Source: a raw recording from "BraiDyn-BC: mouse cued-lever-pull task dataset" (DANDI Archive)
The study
Water-restricted, head-fixed mice learned over 15 sessions to pull a lever with the right forelimb within 1 s of a tone and hold it for water, while the dorsal cortex was imaged through the intact skull.

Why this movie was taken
It is one of many recordings linking cortex-wide activity to behaviour during learning; this excerpt was not chosen for its content. Awake female VG1-GC#129 (VGluT1-Cre::Ai162, 167 days), training day 9. GCaMP6s in excitatory neurons reports population calcium, not single cells. Left panel: blue-excited fluorescence, fixed contrast. Right panel: blue minus violet dF/F, brighter = more active, relative to each pixel's 25th percentile in the clip, -4.5% (black) to +20.4% (white); some blood-flow signal remains on vessels. Olfactory bulbs top, visual cortex bottom, left hemisphere left. 199 frames, 0-59.4 s, about 0.3 s each (9 raw frames averaged, so faster changes blur); scale not recorded. Motion-corrected by the authors; no bleaching correction. Tone (0.2 s) at 3.9 s, followed by a successful pull; water at 4.7 s. Lever pulled 4.6-19.6 and 20.3-25.3 s, then in brief pulls until 56.7 s; licks between 4.1 and 23.6 s. The animal itself is not shown.

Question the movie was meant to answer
How, if at all, does activity across dorsal cortex vary with the tone, lever pulling, licking, water and body movement?

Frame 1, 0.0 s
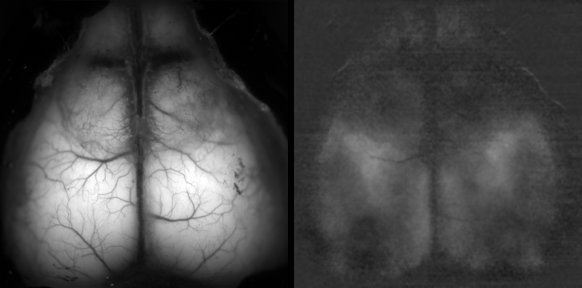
The excitatory neurons of the mouse dorsal cortex form a linked sheet: frontal motor areas (M2, M1) lie behind the olfactory bulbs, somatosensory areas for limbs, trunk and whiskers lie lateral and behind them, retrosplenial cortex flanks the midline, and visual cortex lies at the back. Thalamic input, long-range cortical connections and callosal fibres couple these areas, so the two hemispheres often rise and fall together. GCaMP6s sums calcium from many cell bodies and from the dendrites and axons around them, so the signal follows local population activity with a lag of some hundreds of milliseconds. In a few seconds a tone will call for a right-forelimb pull, whose motor command and touch feedback should weigh toward the left hemisphere, while licking and general arousal would probably engage both.

Now, before the tone, the cortex is quiet but not silent. Activity is modestly raised in a matching oblique band on each side, probably limb and trunk somatosensory cortex with neighbouring barrel cortex, and more weakly along retrosplenial cortex. Frontal motor cortex and much of left visual cortex sit lower. The lever is recorded as pulled at this first moment and body movement is near the session average, with no licks. The band could therefore be the tail of a limb or body movement; callosally coordinated spontaneous activity remains possible, and one frame cannot separate them.

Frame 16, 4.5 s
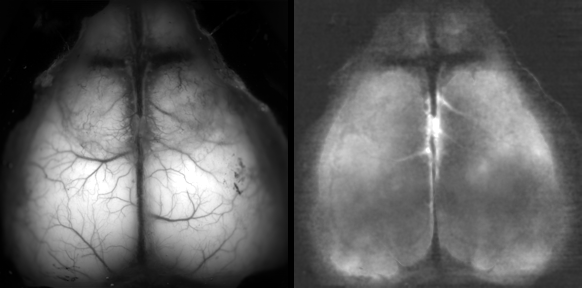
Around the tone, the cortex shifts from local, shifting spontaneous activity to broad bilateral engagement. The limb and trunk somatosensory activity flickers back at 1.5-1.8 s and fades by about 2.7 s, while right visual and neighbouring parietal cortex drops low near 1.2 s without its left partner. Small patches in visual cortex of both hemispheres stand out by 3.0 s. At 3.6 s, M2 and M1 rise together with retrosplenial and posterior cortex, while the olfactory bulbs fall and part of somatosensory cortex stays low. This rise starts just before the tone, so the tone cannot have started it. Body movement is also low over these two seconds, so arousal or anticipation is more likely than a large movement.

After the tone, frontal and retrosplenial activity peaks by 4.2 s, as licking starts and before the pull at 4.6 s. By 4.5 s the balance has moved to lateral frontal and limb-orofacial cortex, raised to about 13% on both sides while M2 and retrosplenial cortex already ease. This fits combined licking, pull preparation and arousal, which overlap too closely to separate. The two forelimb areas are still equal, so nothing yet marks the right forelimb. The sharp signal along the midline sinus and its veins is probably blood or brain movement, not neuronal firing.

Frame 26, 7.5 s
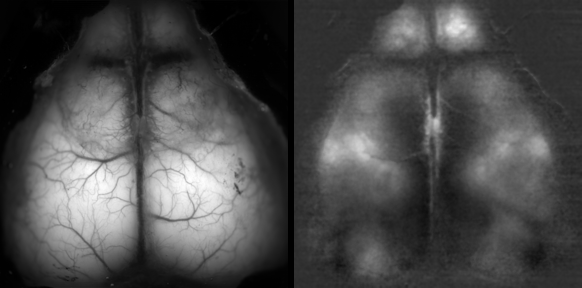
The pull now recruits a strong response on both sides, modestly weighted to the left. Excitatory neurons in left somatosensory cortex, probably the forelimb area and adjoining motor cortex, become far more active by 4.8 s, stay near their peak through 5.7 s at about 18-19%, then decline slowly to about 12% by 7.5 s. The matching right area reaches about 15% and declines in parallel, so a left excess of roughly 4-5% remains throughout. Passive displacement of a forelimb activates contralateral forelimb somatosensory and motor cortex (PMC10097678), so crossed touch and joint feedback could supply the excess. It persists while the lever is held, so it reflects more than pull onset; the fading peak may come from adaptation or reduced motor drive, while licking, water and above-average body movement overlap.

Hindlimb-trunk and lateral, probably orofacial, areas rise on both sides too and remain partly active, fitting posture and licking, while medial frontal, retrosplenial and much of visual cortex fall. The broad engagement thus narrows to sensorimotor areas, although delayed blood flow could exaggerate the drop. Both olfactory bulbs climb from 4.5 s, are strong by 5.1 s and stay high. Mitral and tufted cells may be responding to sniffing around water delivery, but breathing was not measured.

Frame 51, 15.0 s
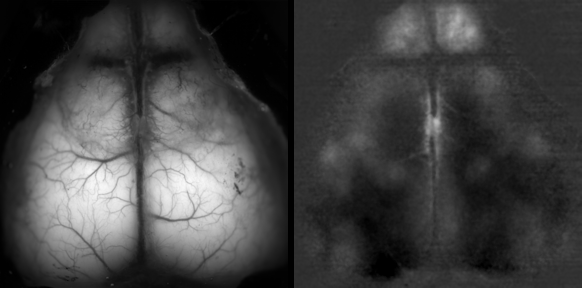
While the lever stays pulled, excitatory cortical activity does not hold steady: it wanes by 9.9-10.5 s, returns on both sides at 11.4 s, and largely subsides by 15.0 s. The left forelimb-area excess had already narrowed by about 8 s, as the first lick bout ended, and is small in the second rise. It therefore tracks the pull-and-drink phase rather than the lever's position alone.

The second rise runs in sequence. Retrosplenial cortex rises first, at 10.5 s, just as licking resumes; frontal motor cortex follows by 11.1 s, and limb and trunk somatosensory cortex peaks at 11.4 s as retrosplenial activity falls. Body movement is about 1.5 times the session average here, so renewed licking and movement are a good explanation. By 12.6 s the activity narrows to paired medial somatosensory patches, probably hindlimb and trunk, while visual and parietal cortex fall well below their earlier level. The posterior drop may be true suppression or delayed blood-volume absorption; the midline vessel signal peaks repeatedly, so blood flow or brain movement probably contributes.

As the cortex quiets at 15.0 s, retrosplenial cortex sits slightly above its neighbours. The olfactory bulbs decline to a low at 11.1 s and recover by 12.0-12.6 s without new water, weakening my earlier link to water delivery; changed sniffing as licking resumes remains possible.

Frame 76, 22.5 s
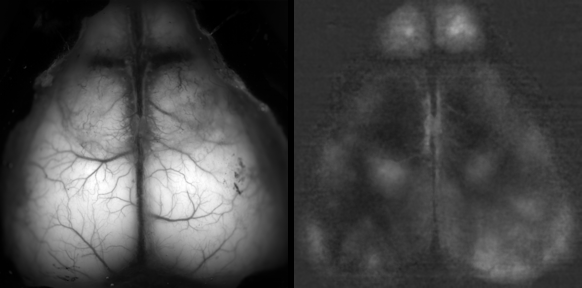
While the lever stays held, excitatory activity moves between networks. Lateral visual areas rise on both sides at 15.3-15.6 s, stronger on the left, with a weaker second rise at 16.2 s. Limb and trunk somatosensory cortex follows at 17.4 s, nearly equally on both sides, while body movement is about 1.7 times the session average and licking continues. This shows that movement without a new pull can engage limb cortex. More medial visual patches stand out at 18.6 s, perhaps from spontaneous activity or eye movement.

The sharpest change surrounds release. Somatosensory activity is already declining after the last lick at 18.7 s, and once the lever is released at 19.6 s, lateral frontal and limb-orofacial cortex falls to its lowest on both sides by 20.1 s, while medial frontal and retrosplenial cortex stays higher. Loss of licking and forelimb drive in this pause could explain the low, though delayed blood flow may deepen it. Retrosplenial cortex is highest at 20.4 s, around the re-pull at 20.3 s, and lateral frontal and limb-trunk areas recover bilaterally by 21.3 s with renewed licking, fitting combined movement more than a purely right-forelimb command.

By 22.5 s that activity has waned despite continued pulling, shortly after licking stops at 21.9 s. A left medial patch, probably hindlimb or trunk, and raised right visual cortex remain.

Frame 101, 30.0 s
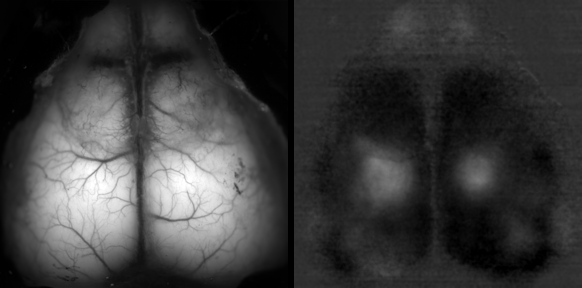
As licking ends and the lever is released, excitatory activity passes through a visual surge to a midline network, then to limb cortex. Activity moves from right to left visual cortex at 22.8-23.1 s, alongside retrosplenial cortex. Frontal and limb areas then rise on both sides at 23.7 s, around the last lick; the strong midline vessel signal suggests that movement or blood flow contributes. Left visual cortex stays active alone and spreads laterally by 24.9 s, so callosal coupling does not lock the hemispheres together. At 25.2 s, around release, visual cortex surges on both sides, still left-weighted; eye movement, arousal or spontaneous activity could drive it.

After release, retrosplenial cortex and, more weakly, M2 rise symmetrically by 26.4 s, while lateral and visual cortex falls very low by 27.0 s. Body movement is also low, so this may be a quieter state; cingulate and retrosplenial cortex are functionally coupled in awake rats (PMC3220684). Retrosplenial activity peaks at a brief pull at 27.6 s and collapses within about 0.6 s as limb cortex rises.

Lateral, probably barrel, patches stand out at 28.8 s as another pull begins. Paired hindlimb-trunk patches appear by 29.4 s and stay through 30.0 s, with raised body movement, so a movement including more than the forelimb is likely. The surrounding low may be suppression or delayed blood flow. The olfactory bulbs fade by 27.3 s, consistent with less sniffing.

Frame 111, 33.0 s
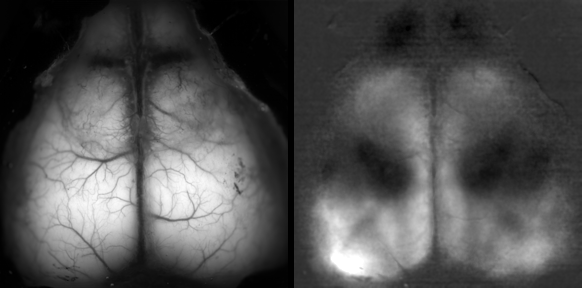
Excitatory activity swings from a somatosensory state to its near opposite. A brief pull at 30.3-30.6 s brings an abrupt frontal recruitment: M2 and M1 go from below baseline to about 6-7% within one 0.3 s step, joined by limb and lateral cortex on both sides while visual cortex stays low. The response is bilateral, so it is not simply a right-forelimb command. By 30.9 s it narrows to somatosensory bands reaching probable barrel cortex, as the olfactory bulbs peak, about half a second after the pull starts. A pull accompanied by whisker or body movement and sniffing is a reasonable guess; no licks are recorded. By 32.1 s most of the cortex is quiet.

Retrosplenial and frontal cortex begin rising at 32.4 s, and left lateral visual cortex joins at 32.7 s. By 33.0 s visual cortex is strongly active on both sides, highest in the left lateral part, which was among the lowest areas just before. Limb-trunk cortex and the bulbs are now low. The midline sinus stays dark beside bright retrosplenial cortex, so this rise is probably largely neuronal. No pull is in progress and body movement is low, so arousal, preparation, eye movement or a spontaneous rebound are better candidates than an ongoing movement. A quiet body can thus accompany strong midline and visual activity.

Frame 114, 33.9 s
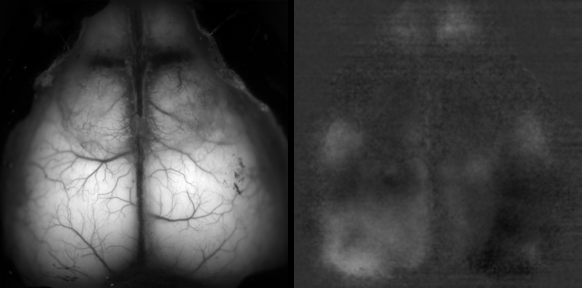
The midline and visual network switches off at a brief pull, and a weaker lateral pattern begins to replace it. Excitatory neurons in frontal, retrosplenial and visual cortex stay active at 33.3 s, then their signal falls steeply in the frame of the pull recorded at 33.6 s and is largely gone from the midline by 33.9 s. GCaMP6s calcium signals usually decay over several hundred milliseconds or more, so firing probably stopped abruptly across these areas together, with delayed blood-volume absorption perhaps deepening the fall. Left visual cortex remains modestly raised while right posterior-lateral cortex drops below its surroundings, so the hemispheres leave this state unequally.

Meanwhile, paired patches at the lateral edge emerge at 33.6 s and stand out at 33.9 s. They lie level with the forelimb area and in front of barrel cortex, so they are probably forelimb or orofacial cortex. The adjoining forelimb area rises by about 3% and hindlimb-trunk cortex climbs from just below baseline, a small response that fits a small pull, though its two-sidedness suggests face or posture too. The olfactory bulbs go from low to raised, more on the right, within about 0.3 s of the pull. They also rose soon after the 30.3 s pull, so sniffing may change together with movement, although breathing was not measured.

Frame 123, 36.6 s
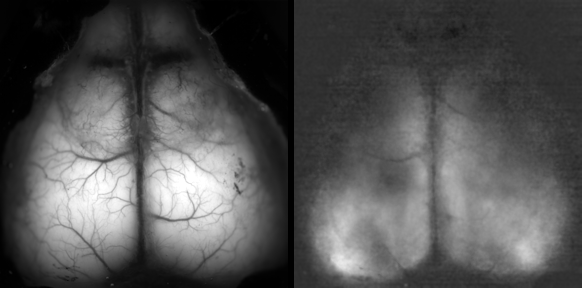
The cortex rebuilds the midline and visual network step by step, so the shutdown near 33.9 s was a brief pause. Visual cortex becomes active on both sides by 34.8 s, but the right side wanes at 35.4 s while the left strengthens by 35.7 s as a ring around a dimmer core, possibly higher visual areas around V1. Retrosplenial and then medial frontal cortex rise to a peak by 36.3-36.6 s, and posterior cortex becomes broadly active on both sides. With the sinus and large veins dark, this looks mainly neuronal. The build-up begins well before the pull recorded at 36.4-36.7 s, while body movement is low, so arousal or preparation fits better than feedback; eye movement or spontaneous activity could also drive its visual part.

Meanwhile, lateral frontal cortex on both sides and a compact left patch, probably hindlimb-trunk cortex, stay below their usual level, whereas the matching right patch stays near baseline. The left patch recovers between 36.3 and 36.6 s, as the pull begins. That seems too fast for blood flow alone, so excitatory firing there probably fell during stillness and returned with movement.

The bulbs stay slightly raised at 34.2 s after the lateral patches fade, then drop by 36.0 s, low again alongside the midline-visual rise and before a pull.

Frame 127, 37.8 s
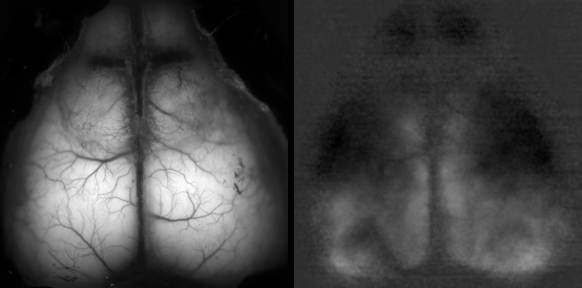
Excitatory activity now separates into a midline-visual network that stays up and a lateral sensorimotor network that shuts down after a pull. Medial frontal and retrosplenial cortex dip at 36.9 s while limb cortex and the bulbs are slightly raised, just after the lever is let go at 36.7 s; they return by 37.5 s as paired M2 patches and retrosplenial strips. Meanwhile a bilateral drop starts in lateral frontal cortex and spreads backward, reaching probable forelimb and orofacial cortex by 37.8 s. It stops short of most of barrel cortex, which only returns to baseline.

Those lateral areas were only weakly active beforehand, so blood flow following their own firing is an incomplete explanation; reduced limb and face drive between movements is a reasonable guess. The pattern resembles 20.1 s, which also followed a release and preceded another pull. No licks surround this one, so a licking pause is not required.

Visual activity broadens on the right until 37.5 s, then weakens on both sides, most in a left core, probably V1. The bulbs fall with lateral cortex, compatible with less sniffing and facial movement.

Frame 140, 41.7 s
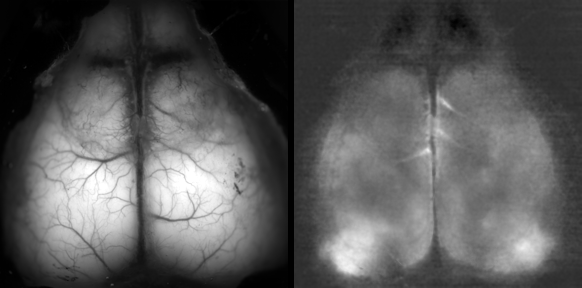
The cortex runs through another full swing, from a somatosensory state back to the midline-visual network. A pull at 38.0-38.4 s ends the lateral shutdown: paired hindlimb-trunk patches become active at 38.1 s, wider limb and lateral cortex at 38.4 s, and the olfactory bulbs rise by 38.7 s. The response is bilateral, so posture or other limbs probably move with the right forelimb. Only focal patches persist at 39.0 s; activity then moves to frontal motor and lateral, probably barrel, cortex at 39.6 s, with no pull recorded.

At 40.5 s, visual cortex, strongest on the left, ignites within one 0.3 s step with retrosplenial and frontal cortex; at 41.1 s the hemispheres are more balanced. Limb-trunk cortex is now among the lowest areas. Because this low includes the patches active about 2 s earlier, delayed blood flow may contribute alongside reduced firing.

At 41.7 s, limb-trunk and lateral cortex rebound, leaving paired lateral visual patches highest. A pull is recorded from 41.5 s, so the rebound fits movement, whereas the midline-visual rise came about a second earlier and may be preparatory or arousal-related. Bright midline veins suggest that movement or blood flow adds to the broad rise. The bulbs have only begun to climb; they lagged earlier pulls by about half a second, so their low does not yet argue against a link.

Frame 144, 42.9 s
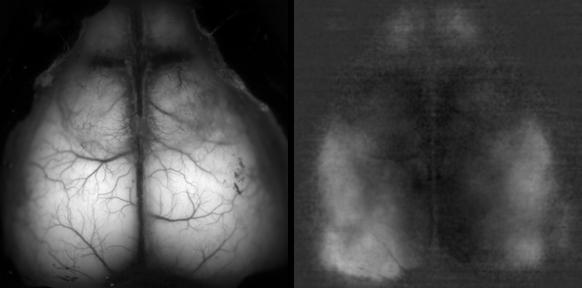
As the pull ends, the cortex narrows from broad engagement to a lateral sensory pattern, with the shutdown advancing outward from the midline. By 42.0 s, excitatory neurons in bilateral limb-trunk and lateral somatosensory cortex are more active, reaching about 8-12%, as the olfactory bulbs recover from their low. By 42.3 s the bulbs are clearly raised, following somatosensory cortex by about half a second, as at earlier pulls. The lever is pulled from 41.5 to 42.1 s, so forelimb movement contributes; the equal response of both sides suggests that posture, face or whiskers move with it, and sniffing may change too, though breathing was not measured.

Medial frontal and retrosplenial cortex fall steeply by 42.3 s, just after release, and keep falling to 42.9 s. The hindlimb-trunk patches fade last among the medial areas, leaving bands in probable barrel cortex and lateral visual activity, which is broader and stronger on the left. Reduced midline-network firing probably starts the drop. The bright midline veins also fade by 42.3 s, so settling movement or delayed blood-volume absorption may exaggerate it.

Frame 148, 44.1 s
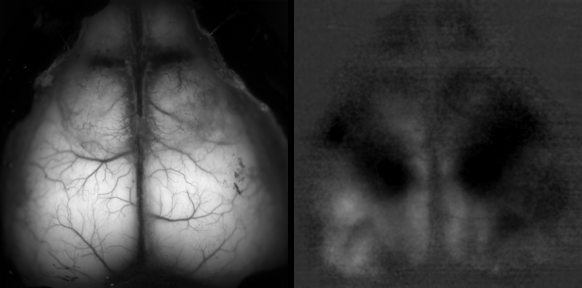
The cortex passes through a brief, nearly global low and re-emerges in the midline–visual state, with limb cortex strongly reduced. The olfactory bulbs drop to baseline by 43.2 s as activity in probable barrel cortex and left visual cortex fades; most of the cortex is quiet by 43.5 s. This joint fall fits sniffing and whisking ending together, though neither was measured.

Paired low cores then form in probable hindlimb-trunk cortex, clearer on the left at first. By 44.1 s the low extends forward and outward on both sides, probably through forelimb to orofacial cortex. The drop at 37.8 s began frontally, so this suppression has no fixed direction. It follows the body map more than the vessels, favouring reduced limb and face drive, although delayed blood flow after the activity at 42.0 s may deepen it.

Retrosplenial strips begin rising at 43.8 s, and medial frontal cortex follows, more on the left. Left lateral visual patches strengthen while right visual cortex stays weak, so the midline recovers more evenly than the visual areas.

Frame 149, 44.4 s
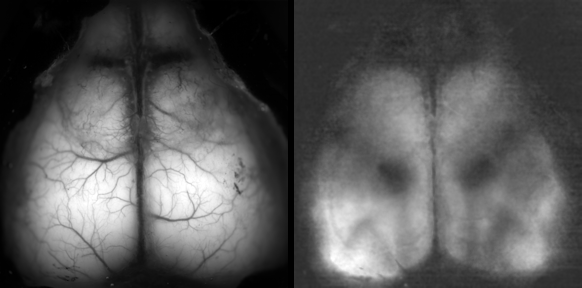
The midline-visual network's rise turns into a nearly cortex-wide surge within one 0.3 s step, as a brief pull begins at 44.3 s. Excitatory neurons in M2, M1 and retrosplenial cortex rise together on both sides, M2 from about baseline to 9%, and left visual cortex rises most. The left stays ahead, with the highest signal around a dimmer core, probably higher visual areas around V1, but right posterior-lateral cortex has now joined after lagging at 44.1 s. Retrosplenial activity was already climbing before the pull, so preparation or arousal probably starts this phase, and movement then adds the wider rise. The involvement of visual cortex and both hemispheres goes beyond a right-forelimb command; an eye movement alone would not readily explain the frontal rise. The sinus stays dark and the olfactory bulbs stay low, which argues against a blood-flow or illumination artefact.

The limb-orofacial suppression lifts too, leaving mainly paired low cores in probable hindlimb-trunk cortex and weaker lateral remnants. That recovery coincides with the pull and is fast for blood flow, so renewed limb drive is likely and I gave delayed blood flow too much weight in the wider low; it may still contribute to the cores, where reduced firing probably persists.

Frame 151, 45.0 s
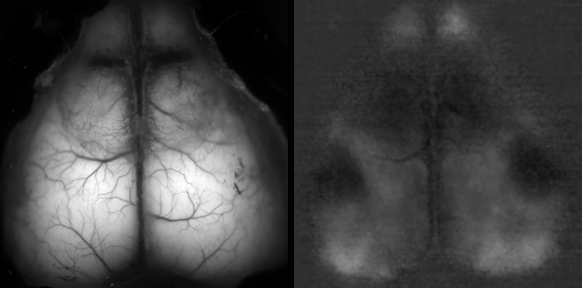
The surge proves brief: the excitatory network shuts off almost as fast as it ignited, as the short pull ends, and suppression moves to different areas. By 44.7 s, when the lever is let go, the signal has fallen steeply over frontal, retrosplenial and visual cortex on both sides, so their shared drive probably stopped abruptly. A drop this fast is quick for GCaMP6s decay, so blood-volume absorption or movement may add to it. By 45.0 s, M2 and M1 lie below their usual level, while posterior visual cortex stays raised and has become more even between hemispheres.

The low hindlimb-trunk cores fill in as the cortex around them falls, and paired lows form laterally, probably in barrel cortex. Barrel cortex had been less active than visual cortex, so delayed blood flow alone poorly explains why it drops lower; reduced whisker drive is a plausible guess.

The olfactory bulbs rise modestly at 44.7 s, stronger on the right, about 0.4 s after the pull began, the same order as at earlier pulls. Barrel cortex falls while they stay up, so bulb activity here follows the pull and limb recovery rather than barrel cortex; changed sniffing with movement remains a guess.

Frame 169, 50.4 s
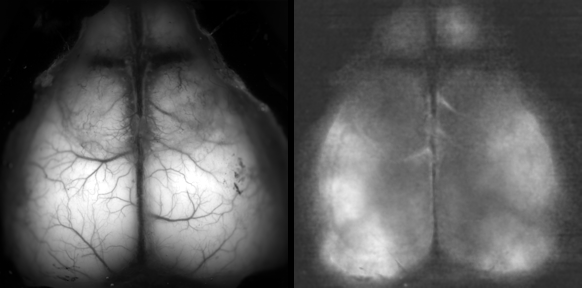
Visual cortex first holds activity while the midline is low, then recruits retrosplenial cortex, before a pull and body movement bring a broad sensorimotor state. At 45.9 s, frontal, retrosplenial and right visual neurons are modestly active while parts of left visual cortex fall low. By 46.8 s the left has recovered as a ring around a dim core and the right is patchy. A brief pull at 46.9-47.2 s brings only a small limb response. At 47.7 s the left ring stands out while frontal cortex is low and retrosplenial cortex weak, so I treated the midline-visual network as too much of a unit.

Visual activity then strengthens bilaterally to a peak at 49.2-49.5 s, strongly left-dominant, and left retrosplenial cortex rises with it to about 13%, so the two rejoin while M2 stays low. By 48.9 s the left activity also reaches posterior barrel cortex. Arousal, eye movement or spontaneous activity could drive this. Round low cores persist in both hindlimb-trunk areas, suggesting reduced limb drive.

By 50.4 s the cores have filled in, and lateral somatosensory cortex, probably barrel and orofacial, is strongly active on both sides. The lever is pulled from 50.2 s and body movement is high, so movement is the likely cause; bright midline veins suggest some motion or blood-flow signal too. The right bulb rises first, from 48.9 s, before the pull, so bulb activity is only loosely tied to it.

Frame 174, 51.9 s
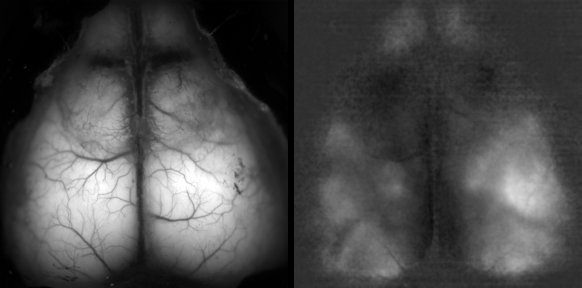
Excitatory activity narrows from broad engagement to a somatosensory sequence that passes from left-weighted to right-weighted. Left lateral cortex, probably barrel and orofacial, leads through 50.7-51.0 s. The medial hindlimb-trunk patches then join on both sides, while right barrel cortex strengthens to a peak near 51.3 s. The left side fades first, leaving its hindlimb-trunk patch distinct at 51.6 s, and right barrel cortex dominates by 51.9 s. The lever is pulled only until 50.6 s, but body movement is about 1.6 times the session average over these two seconds, so a wider body movement probably prolongs the response. Whisker and body input crosses the midline, so this order could reflect right-sided then left-sided whisker movement or contact; a right-forelimb pull alone would not explain the late right bias.

The midline veins turn dark by 50.7 s while this activity persists, so the blood-flow or motion contribution I raised was brief and the lateral response is probably mainly neuronal. Retrosplenial and frontal cortex fall meanwhile, with M2/M1 lowest, especially on the left; reduced firing and delayed blood flow could both contribute. The olfactory bulbs peak around 51.0-51.3 s, about a second after the pull began, and fade while right barrel cortex stays active, compatible with a sniffing bout only partly coupled to whisking.

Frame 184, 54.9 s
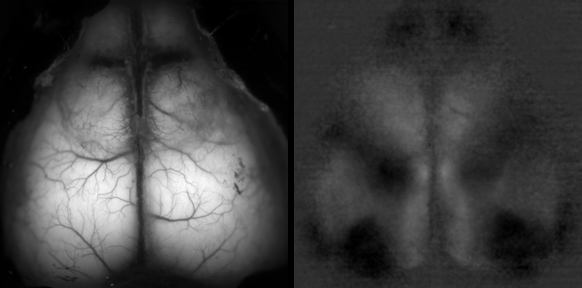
The midline network turns on without visual cortex, after a right-weighted somatosensory state breaks up. Right barrel activity fades by 52.5-52.8 s, leaving a hindlimb-trunk patch and, at 52.8 s, a right lateral visual patch. Excitatory neurons in somatosensory and lateral frontal cortex start rising at 53.1 s and are broadly active on both sides by 53.4 s, around a brief pull at 53.3-53.5 s. This quickly narrows to paired hindlimb-trunk patches at 54.0 s, stronger on the right, so posture or other limbs probably contribute; a right-forelimb command alone would not explain that bias. The olfactory bulbs stay below baseline, recovering only slightly after this pull, so body-related activity does not require a clear bulb response.

M2/M1 begins recovering by 54.3 s, while retrosplenial cortex is still low, and by 54.9 s both are active bilaterally although body movement is at its lowest. The dark sinus favours a neuronal rise. Paired lows form in visual cortex, probably V1, and in hindlimb-trunk cortex, deeper on the left. Reduced firing probably contributes, with possible delayed blood flow. This reverses the 47.7 s pattern, so visual and midline areas can each activate alone.

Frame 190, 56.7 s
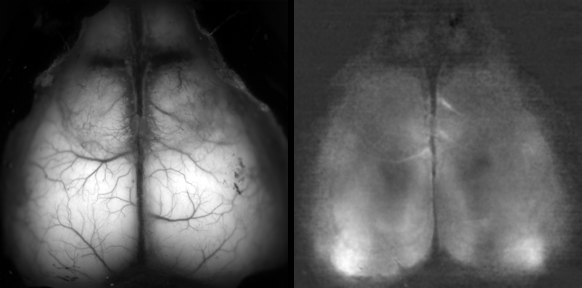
Visual cortex swings from deep suppression to its strongest bilateral activity of this interval, while retrosplenial and medial M2 cortex stay active throughout. The paired visual lows, probably centred on V1, deepen and spread by 55.2-55.5 s, alongside hindlimb-trunk cortex. Visual cortex was only modestly active about a second before, so delayed blood flow alone explains this poorly; reduced excitatory firing is more likely. Frontal activity shrinks toward the midline meanwhile, but M2 beside the midline keeps pace with retrosplenial cortex, so the two hold together as a midline network while the rest of the cortex is low. Body movement is near its minimum, so this is a still-body state.

Left lateral and visual cortex recover first at 55.8 s, the right follows by 56.1 s, and lateral visual patches ignite on both sides by 56.4 s, stronger on the left, as retrosplenial activity also peaks. A rebound from suppression, eye movement or rising arousal could drive this.

By 56.7 s, activity spreads across most of the cortex, the hindlimb-trunk cores nearly fill, and the bulbs begin recovering. The last recorded pull is at 56.5-56.7 s, so movement probably adds the limb and frontal part; bright midline veins suggest some blood-flow or motion signal too. The visual and midline rise clearly began earlier.

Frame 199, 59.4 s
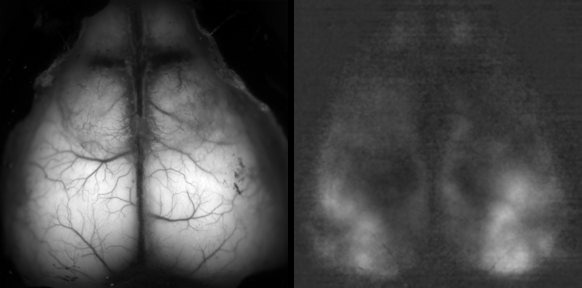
The cortex narrows from its broad surge to a lateral sensory state, then passes activity back toward visual cortex. By 57.0 s, within half a second of the pull that ended at 56.7 s, the bulbs and the lateral edges, probably orofacial and barrel cortex, rise as frontal and retrosplenial activity falls. By 57.6-58.2 s the bulbs are strongly active and the midline areas low, with right barrel cortex outweighing left. This resembles the sequence after the 41.5 and 50.2 s pulls, so it is probably the tail of the same movement, with sniffing and whisking as a reasonable guess. The bright midline veins fade early, so the persisting lateral signal is probably mainly neuronal.

Bulb and lateral activity wane together from 58.5 s, again supporting a loose link. By 59.4 s, oblique bands through posterior-lateral and visual cortex are active on both sides, stronger on the right, so the earlier left visual dominance is not fixed. Faint retrosplenial strips return beside low hindlimb-trunk cores, perhaps starting another midline-visual phase. Body movement has fallen well below average by now and no pull or lick is recorded, so this last shift toward visual cortex more likely reflects arousal, eye movement or spontaneous activity.

